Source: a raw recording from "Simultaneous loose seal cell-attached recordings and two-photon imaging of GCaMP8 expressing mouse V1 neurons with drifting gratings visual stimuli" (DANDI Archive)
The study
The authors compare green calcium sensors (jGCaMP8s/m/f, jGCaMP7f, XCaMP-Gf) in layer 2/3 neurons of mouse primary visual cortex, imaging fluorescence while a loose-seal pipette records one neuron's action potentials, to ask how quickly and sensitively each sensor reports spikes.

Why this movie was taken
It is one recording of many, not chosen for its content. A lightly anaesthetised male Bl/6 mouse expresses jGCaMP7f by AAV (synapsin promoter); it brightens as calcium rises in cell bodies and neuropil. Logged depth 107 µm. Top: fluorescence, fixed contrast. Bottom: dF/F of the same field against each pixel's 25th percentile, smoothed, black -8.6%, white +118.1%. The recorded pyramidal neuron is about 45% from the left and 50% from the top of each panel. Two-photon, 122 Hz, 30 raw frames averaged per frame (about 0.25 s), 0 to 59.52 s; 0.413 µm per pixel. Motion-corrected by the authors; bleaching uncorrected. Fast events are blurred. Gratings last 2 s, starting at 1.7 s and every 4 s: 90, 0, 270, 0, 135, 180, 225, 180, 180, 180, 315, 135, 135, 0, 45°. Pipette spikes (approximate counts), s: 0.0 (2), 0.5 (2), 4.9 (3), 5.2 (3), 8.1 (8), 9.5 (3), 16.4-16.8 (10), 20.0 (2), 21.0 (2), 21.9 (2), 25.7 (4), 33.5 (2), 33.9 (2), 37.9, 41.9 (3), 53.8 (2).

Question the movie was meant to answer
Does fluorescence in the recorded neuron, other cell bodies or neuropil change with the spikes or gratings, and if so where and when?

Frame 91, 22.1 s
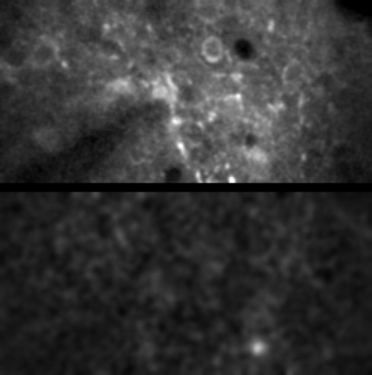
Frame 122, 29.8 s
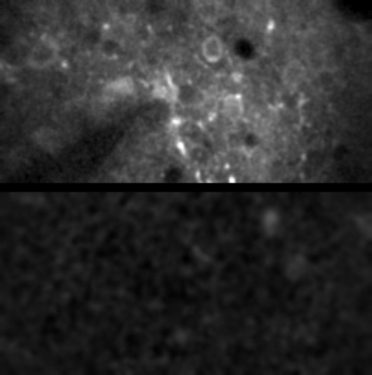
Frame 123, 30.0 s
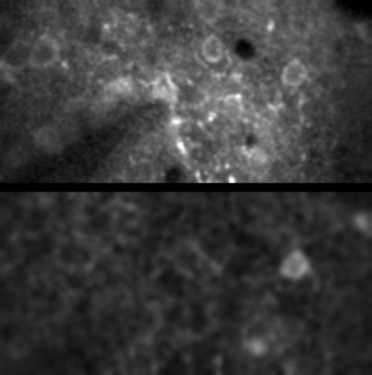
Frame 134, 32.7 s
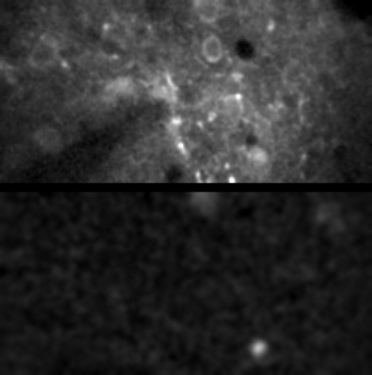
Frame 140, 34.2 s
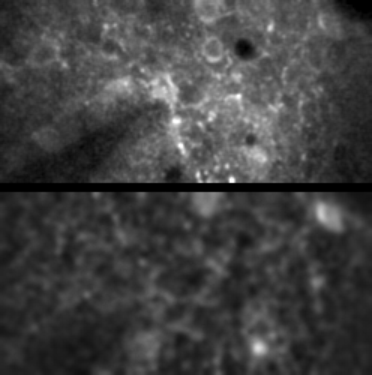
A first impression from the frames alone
A small onset-timed spike response seems to emerge part-way through the recording and is nearly hidden from the calcium signal. Spikes are logged close to six of the ten onsets from 21.7 s (21.9, 25.7, 33.9, 37.9, 41.9, 53.8 s) but to none of the first five. Most are 1-3 spikes, giving faint or uncertain somatic rises just as neuropil also rises, so fluorescence alone would miss them. The 25.7 s event is probably too early to be visual. Three of the six are 180° onsets, but 315° and 0° also appear, so this may be an untuned transient or a change in anaesthetic state.

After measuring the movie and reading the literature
Onset spikes real; late "emergence" cannot be tested
One mouse visual-cortex neuron fired just as the grating appeared on six of the last ten presentations and none of the first five, but early and late presentations used mostly different directions, so a change in the cell cannot be told from a change in what was shown, and the calcium signal shows at least three of the six events clearly.

Whether this neuron's onset response emerged part-way cannot be tested in this clip. The early gratings were 90, 0, 270, 0 and 135°; five of the six onset-locked events came with 180, 225 or 315°, which were not shown early. Only 0 and 135° occur in both epochs, 0/3 against 1/3, and that comparison has no power.

The timing itself is in the log. Bursts fall 0-0.2 s after onset on 6 of the last 10 trials and 0 of the first 5. Evidence for locking is moderate and post hoc: shift p=0.037-0.089 in short windows, none over the whole grating (p=0.71). The early-late contrast is stronger by shift (p down to 0.005) but Fisher gives 0.04-0.28 by short window. By burst it is 0 of 9 against 6 of 7, as non-onset bursts nearly cease, 9 then 1. Those counts favour the reader.

Direction preference would produce the list without any change, and I hold it likeliest at 40%. It too is unproven: 180/225° gives 4/5 against 2/10 overall (p=0.089), but only 4/5 against 2/5 within late trials (p=0.52). Preference and time are confounded both ways. In the same mouse's other clip, a neuron's spikes on 4/4 0/180° trials all come by trial 7, which by time alone looks like a lost response; there the tuning survives time-matching (4/4 against 0/3, p=0.029).

The tissue was visually responsive on some early trials: a neighbour rises 80% and 89% at early 0°. But two of five early trials had no field rise. A change in this cell, its seal or an applied current remains open; the paper says a small subset of recordings had DC current.

"Nearly hidden from calcium" is too strong. Depending on mask and ring, 3 to 5 of 6 onset events exceed every spike-free window, and 5 or 6 exceed the 95th percentile. The events at 25.7, 33.9 and 53.8 s pass for all nine choices; 37.9 s, one spike, is borderline. Simultaneous neuropil rises are real.

Processing: spike times come from the pipette, so averaging cannot create the locking, but 0.1 s rounding, approximate spike counts and 0.25 s frames hide latency. Excerpting could: the clip is 7,290 of 19,520 frames and sets which directions are "early".

No other movie repeats it: 0 of 75 onsets in 5 clips, most firing little. The nearest paper opened, PMC8060029, already treats few-spike detection and neuropil correction. What remains is one cell and six events.

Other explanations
(1) Chance alignment of sparse bursts with a post hoc window and split, 25%. For: locking p only 0.037-0.089 in short windows and 0.71 for the whole grating. Against: early-late shift p down to 0.005, burst-level p=0.0009, 6/15 vs 0/75 onsets elsewhere (p=8e-6, different cells and window chosen on this one).
(2) A real change part-way (cortical state, seal, applied current), 25%. For: non-onset bursts fall 9 to 1; 0° 0/2 to 1/1. The paper says a small subset of recordings had DC microstimulation; whether this one did is unknown. Against: no significant trend in field response, similar field variability in each third. Bursts also thin out in the other clips pooled (19 before, 12 after 21.7 s, p=0.008), though not in 15971985 (4, 5); clip choice may contribute.
(3) Trial-by-trial network recruitment alone, 5%. Field rise 7.1% on hits vs 3.0% on misses (p=0.066; late only 7.1 vs 4.1%, p=0.17); prestimulus level no different (p=0.95).
(4) Early onset spikes missed by the log, under 5%. Corrected soma rises only 1.9% and 1.1% at 1.7 and 13.7 s; the onsets at 5.7, 9.7 and 17.7 s follow bursts, so small responses there are not excluded.
25.7 s pre-visual or visual: cannot tell. Its soma rise appears in the frame starting 25.82 s, not 25.58 s, at 0.25 s per frame.

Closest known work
Nearest: PMC8060029 (opened by passages), cell-attached plus GCaMP6 imaging in L2/3 mouse V1. Same: detectability of few-spike events and neuropil factor (about 0.82) against ground truth; isoflurane was adjusted, making firing rates fluctuate. Differs: GCaMP6 transgenics; 1- and 2-AP events often missed in population-style imaging (often <10%, about 20-30%). Left as new: only one cell's onset-timed bursts with jGCaMP7f.
PMC4338011 (opened by passages): isoflurane vs awake V1 calcium imaging; tuned responses, visually evoked neuropil, recording-order control; no spike record and no within-minute emergence.
PMC7092962 (opened by passages): superficial neurons respond poorly to gratings; no onset spikes.
PMC10060165 (source, opened by passages): supplies the data, not this analysis.
Eight searches, read as titles and abstracts, found no paper on part-way emergence of onset spikes.

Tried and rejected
Matched-direction test: no power. Same-mouse clip 15971985 as a lesson in order: spikes on 4/4 0/180° trials and 0/11 others, all by trial 7 (p=0.0007); time-matched, within the first seven trials, 4/4 vs 0/3 (p=0.029), so its tuning survives, unlike the tuning here. Prestimulus field level: p=0.95. Field rise at non-onset bursts vs shuffle: p=0.09. Motion, duplicate frames, bleaching: none found. The first soma run crashed after building its masks; these were reused in a check and varied in a check.
My earlier draft took the matched-direction p=1.0 and p=0.34 as evidence against a change and "five of six" as mask-independent; both are withdrawn.

